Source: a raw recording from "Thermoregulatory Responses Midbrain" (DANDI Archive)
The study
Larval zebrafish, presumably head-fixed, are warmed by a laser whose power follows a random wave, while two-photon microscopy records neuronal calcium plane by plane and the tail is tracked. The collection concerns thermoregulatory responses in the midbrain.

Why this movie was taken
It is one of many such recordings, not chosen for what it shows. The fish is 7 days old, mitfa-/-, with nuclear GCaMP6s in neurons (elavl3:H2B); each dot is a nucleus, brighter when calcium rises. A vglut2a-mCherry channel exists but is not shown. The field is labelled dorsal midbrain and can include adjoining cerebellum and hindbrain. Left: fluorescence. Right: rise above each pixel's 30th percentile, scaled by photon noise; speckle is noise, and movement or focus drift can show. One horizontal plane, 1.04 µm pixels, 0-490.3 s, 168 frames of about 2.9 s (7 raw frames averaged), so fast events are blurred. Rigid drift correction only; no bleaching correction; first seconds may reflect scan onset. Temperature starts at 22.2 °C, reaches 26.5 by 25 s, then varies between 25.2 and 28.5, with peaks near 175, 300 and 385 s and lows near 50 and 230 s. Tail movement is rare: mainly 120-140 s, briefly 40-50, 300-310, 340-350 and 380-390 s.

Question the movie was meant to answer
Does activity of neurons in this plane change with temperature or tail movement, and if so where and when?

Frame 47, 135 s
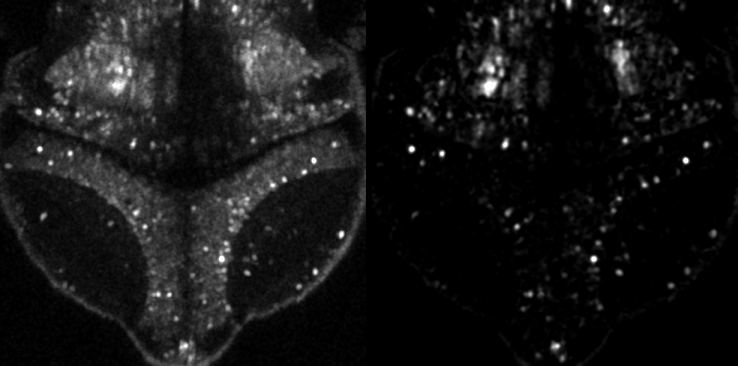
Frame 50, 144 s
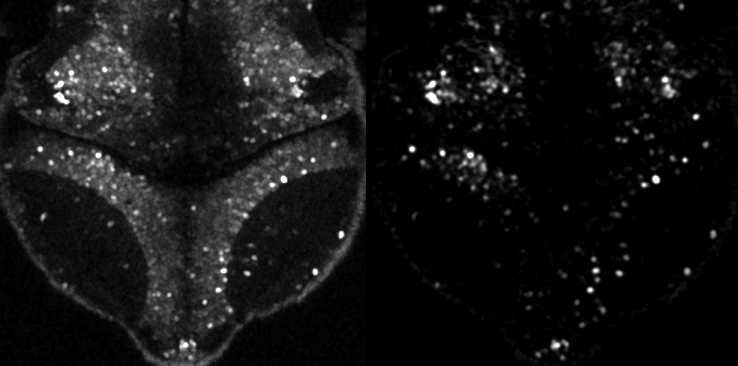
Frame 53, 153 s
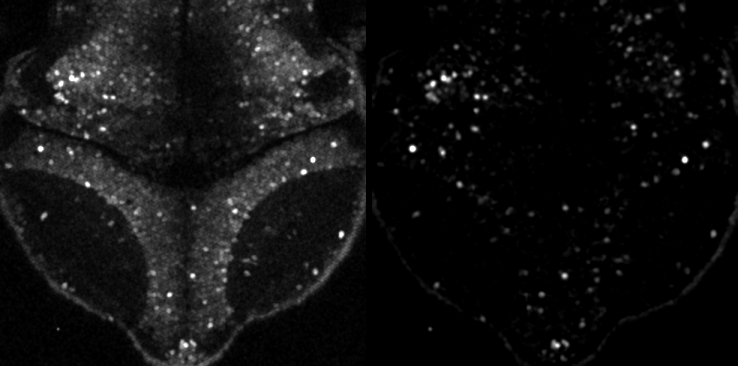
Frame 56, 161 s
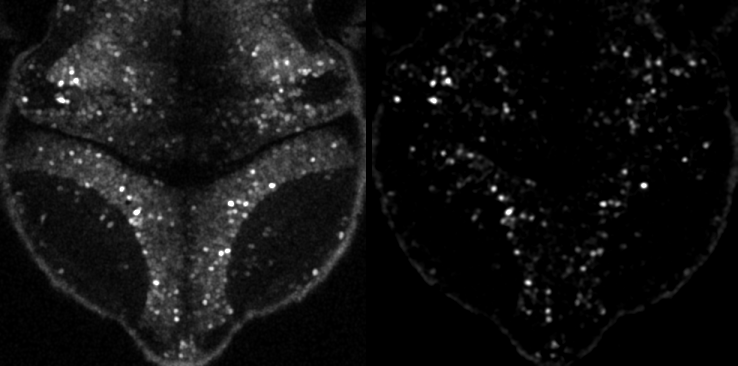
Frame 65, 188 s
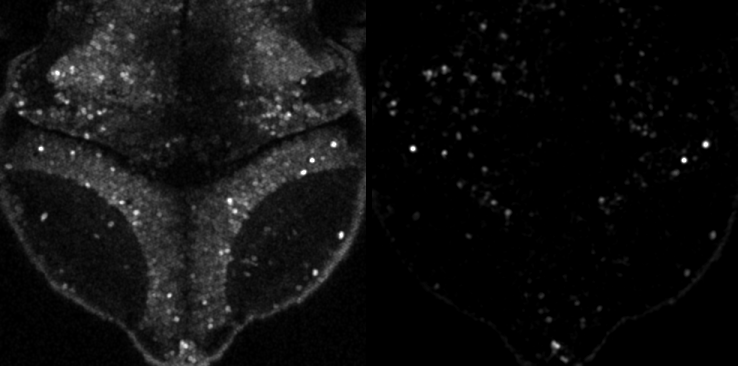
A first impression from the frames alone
A scattered, bilateral set of tectal neurons follows warming without swimming. Seen: selected nuclei in both lobes, intermixed with quiet neighbours, rise at 156-167 s as the fish warms and dim by 188 s as it cools. Similar scattered activity accompanies other warm phases, including 250 and 332 s without reported tail movement. The earlier analysis counted about 30 nuclei that followed temperature in both halves, against at most one with substituted temperature records. Known: the tectum is studied mainly as a visual structure. Inference: a thermal or arousal-related input reaches specific tectal cells. Heating-laser light seen by the retina is the main rival.

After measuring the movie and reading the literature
Some tectum neurons brighten with warming in one fish
In one plane of one young zebrafish, 33 of 307 detected nerve cells in the brain's main visual area, on both sides, became active with most of the laser-warming episodes (10 of 13 temperature peaks), largely without swimming; whether they sense warmth or the laser's light is untested, and three other fish did not repeat it by the same test.

What could not be tested comes first: there is no light-only control, eye removal or neighbouring plane, and the same test in three other dorsal fish came out negative (21/313, 3/193, 4/259 tectal cells; p=0.12-0.24). The finding therefore concerns one plane of one fish.

There it holds. Of 307 detected tectal nuclei, 33 rise with the fish's own temperature record in both halves of the movie and 3 fall; scrambled records give a median of 0 (95% 4), and other fishes' records 0 or 1. Cells chosen from one half follow temperature in the other at r=0.74. At 156-168 s they average dF/F 1.46 against 0.39 for other tectal cells, with rises near 20, 250, 332 and 385 s too. Ten of 13 temperature peaks had a clear response; 358, 423 and 479 s did not. Outside tail movement the detrended r is 0.74.

The cells are bilateral but medial (31/172 versus 2/135 lateral), not mainly rostral (12/97 versus 21/210). Neighbours are mostly weak (median r 0.11), though their average has r=0.36.

Could the processing have made this? The noise-scaled right panel was not used for measurement. Averaging seven raw frames and 5 s temperature samples limit timing to a few seconds, so lead or lag is not resolved, but would not make selected nuclei follow temperature. Saturation is at most 0.26% of pixels per frame. Rigid correction removes no focus change: quiet pixels show a slight heat-linked excess. Yet skin and image similarity do not follow temperature, and 33 against 3 is lopsided for a focus shift.

Cause is inferred. Heat, direct or through arousal, is most likely (about 65%). Laser light remains possible: temperature is computed from laser strength, a power-like estimate fits as well or better, and the cells were bright in frame 1 before warming. Against light, they were low at 9-12 s and not enriched for scan-onset cells. For arousal, all nuclei together follow temperature at r=0.43. Whether the response adapts is unsettled: a high-pass fit says yes, detrended regression says temperature dominates.

The source paper (PMC10310322, opened in part) reports temperature-driven neurons broadly across the brain and plots their midbrain share; 'tectum' found no match and the figures were not seen. Tectal responses to sound and water flow are known. What remains new is the medial tectal pattern in one fish: a new case of a known kind.

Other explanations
1) Response to heating-laser light, about 20%. For: visual area; power-like estimate (T plus lag times dT/dt) reaches r=0.72 from 26 s and from 9 s, versus 0.66 and 0.55 at best for temperature; brightness in frame 1. Against: low activity at 9-12 s; no scan-onset enrichment. Infrared light should be nearly invisible to fish (background knowledge; wavelength not found in the text read).
2) Arousal or excitability rising with warmth, about 20%, counted within the 65%. For: mean of all nuclei r=0.43; dense right-lobe bursts near warm peaks. Against: few positives outside the tectum (3 of 298); r=0.64 without burst frames. The flat 'quiet tectal' trace (r=0.05) is no evidence, since those cells were chosen for low r.
3) Heat-linked focus shift or expansion, about 7% as main cause. For: slight quiet-pixel excess here, larger in the other movies; neighbours' averaged trace r=0.36; the source names heating expansion as a problem and used scan stabilisation. Against: 33 positive to 3 negative; peak dF/F up to 5; image similarity and skin unrelated to temperature.
4) Motor, about 3%. Against: r=-0.11; coupling persists outside tail movement. Tail data are 10 s means, so brief movements could be missed.
5) Chance from slow signals, about 3%. Against: phase, circular-shift and substitution nulls.

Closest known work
Nearest opened: PMC10310322 (opened in part; source paper). Same dataset and question; temperature-driven cells broadly across the brain, with the midbrain share of each type. What is left as new: only the place and pattern in one fish, 33 of 307 medial tectal cells, which the text read does not discuss. PMC5777135 (keyword passages): says tectal neurons respond to auditory and water-flow stimuli (citing Thompson 2016 and Vanwalleghem 2017, not opened) and describes hypothalamic input to tectum; same idea of non-retinal drive, no match on temperature. PMC7390641 (keyword passages): temperature alters tectal responses to a visual target; there temperature was a background condition. Haesemeyer 2018 (rate-of-change temperature neurons): known only through citation in the source paper, not opened.

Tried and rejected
Rostral concentration: not supported; medial instead. Motor, skin, neuropil, background, drift: do not explain it. Scan-onset overlap: no enrichment. Laser power versus temperature: inconclusive, slightly favouring power in some settings. Adapting response: high-pass fit favours it, detrended regression and zero lag do not, so withdrawn as a claim. First tectal border was too low (24/206), redrawn by eye (33/307). Same-test replication: 0 of 3. High-pass replication: more negatives than positives with heat-linked image change.

